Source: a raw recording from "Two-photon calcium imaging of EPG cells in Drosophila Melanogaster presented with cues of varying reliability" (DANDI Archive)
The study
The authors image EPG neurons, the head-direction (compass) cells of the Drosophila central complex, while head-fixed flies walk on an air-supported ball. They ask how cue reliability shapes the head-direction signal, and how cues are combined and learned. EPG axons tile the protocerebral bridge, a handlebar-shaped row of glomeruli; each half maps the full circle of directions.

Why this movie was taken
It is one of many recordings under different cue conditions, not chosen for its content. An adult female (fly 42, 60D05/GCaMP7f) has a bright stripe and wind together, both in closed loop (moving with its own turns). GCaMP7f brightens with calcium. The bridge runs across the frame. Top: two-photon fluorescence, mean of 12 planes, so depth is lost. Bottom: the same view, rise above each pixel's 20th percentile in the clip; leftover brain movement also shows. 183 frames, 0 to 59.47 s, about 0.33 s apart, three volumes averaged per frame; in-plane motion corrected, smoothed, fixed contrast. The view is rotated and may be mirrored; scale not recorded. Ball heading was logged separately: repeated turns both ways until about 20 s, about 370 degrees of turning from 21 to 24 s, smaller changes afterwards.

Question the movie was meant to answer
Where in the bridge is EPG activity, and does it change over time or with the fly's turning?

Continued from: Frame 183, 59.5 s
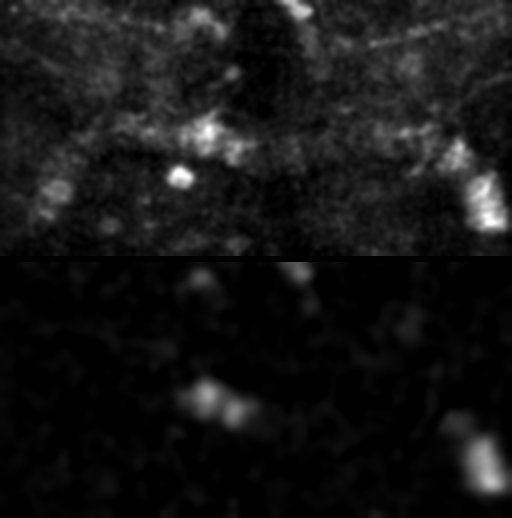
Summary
EPG neurons hold the fly's heading estimate as one bump of activity. From other work, recurrent excitation and inhibition sustain it, self-motion signals shift it, and visual and wind cues anchor it. EPG axons copy it into both halves of the bridge, where the two copies moved together. Between 0 and 20 s the bump swung repeatedly both ways, wrapping across the seam by 2.3 s and back by 11.8 s, with broad activity from 14.7 to 15.4 s. It straddled the seam at 21.2 s, crossed the middle from 22.2 to 23.2 s and regained the seam by 23.5 s: about one circuit in 2.3 s. It then retreated about 130 degrees by 24.5 s, moved on, and held its position while dimming from about 27 to 30.7 s. It stepped backward past the seam by 32.7 s and from 33.3 s stayed mostly near it, rocking about a glomerulus at a time. From 52.9 to 54.6 s it moved back across the seam, returned over it by 55.2 s and, after a brief excursion at 55.5 s, settled until 59.5 s.

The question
EPG activity occupied matched positions in the two halves of the bridge: outer in one with inner in the other, both middles, or all four ends at the seam. Location and change over time are answered clearly: compare 0.0, 22.2, 33.3 and 59.5 s. The bump also follows the fly's turning, imperfectly. Its position agrees best with logged heading at a lag of about 0.3 s, better than with heading shifted to wrong times; a lag of about 0.2 s is known from other work [PMC10881393]. The clearest case is 21 to 24 s, when logged heading rose 371 degrees and the bump advanced about 380, so gain is near one. The backward step by 11.8 s, the hold at 27 to 30 s and the rocking between 42 and 45 s also match. Around 16.5 and 54 s the bump lay 125 to 140 degrees from where heading predicts. The log has one value per 1.5 s, so fast turns between samples cannot be excluded, and stripe, wind and self-motion cannot be separated here.

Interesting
1. Bridge activity was strongest during the large turn (22 to 24 s) and weak in steady holds (30, 59 s), and across the clip it rose modestly with the amount of turning logged. Two other recordings from this dataset show the same tendency, and stronger bumps at higher turning speed are known from other work [PMC9729112]. Confidence is moderate for strength. Width, apart from the blurred large turn, was similar early and late; other work found that amplitude but not width varies with angular velocity [PMC5440168]. Test: relate both to turning speed in single volumes, controlling for bump position.

2. The two copies differed repeatedly: one half kept a bright outer spot and dim bend (14.7, 22.2 s), and at the seam the outer ends outshone the inner glomeruli (33.3 s). The same fly shows the bright outer spot in another recording, while a different fly does not, which favours a lasting feature of this fly such as uneven labelling or depth over a momentary difference in drive. Test: segment glomeruli in 3D, with a calcium-independent marker and more flies.

3. For about 2 s from 52.9 s the bump left its place and returned although logged heading at 52.5, 54.0 and 55.5 s was almost constant. This could be an error of the estimate that the cues then corrected, or two fast turns missed by the log; confidence is moderate that it is more than imaging movement, low for the cause. Test: compare it with heading and cue positions at full rate, and ask whether such departures become commoner when a cue is removed.

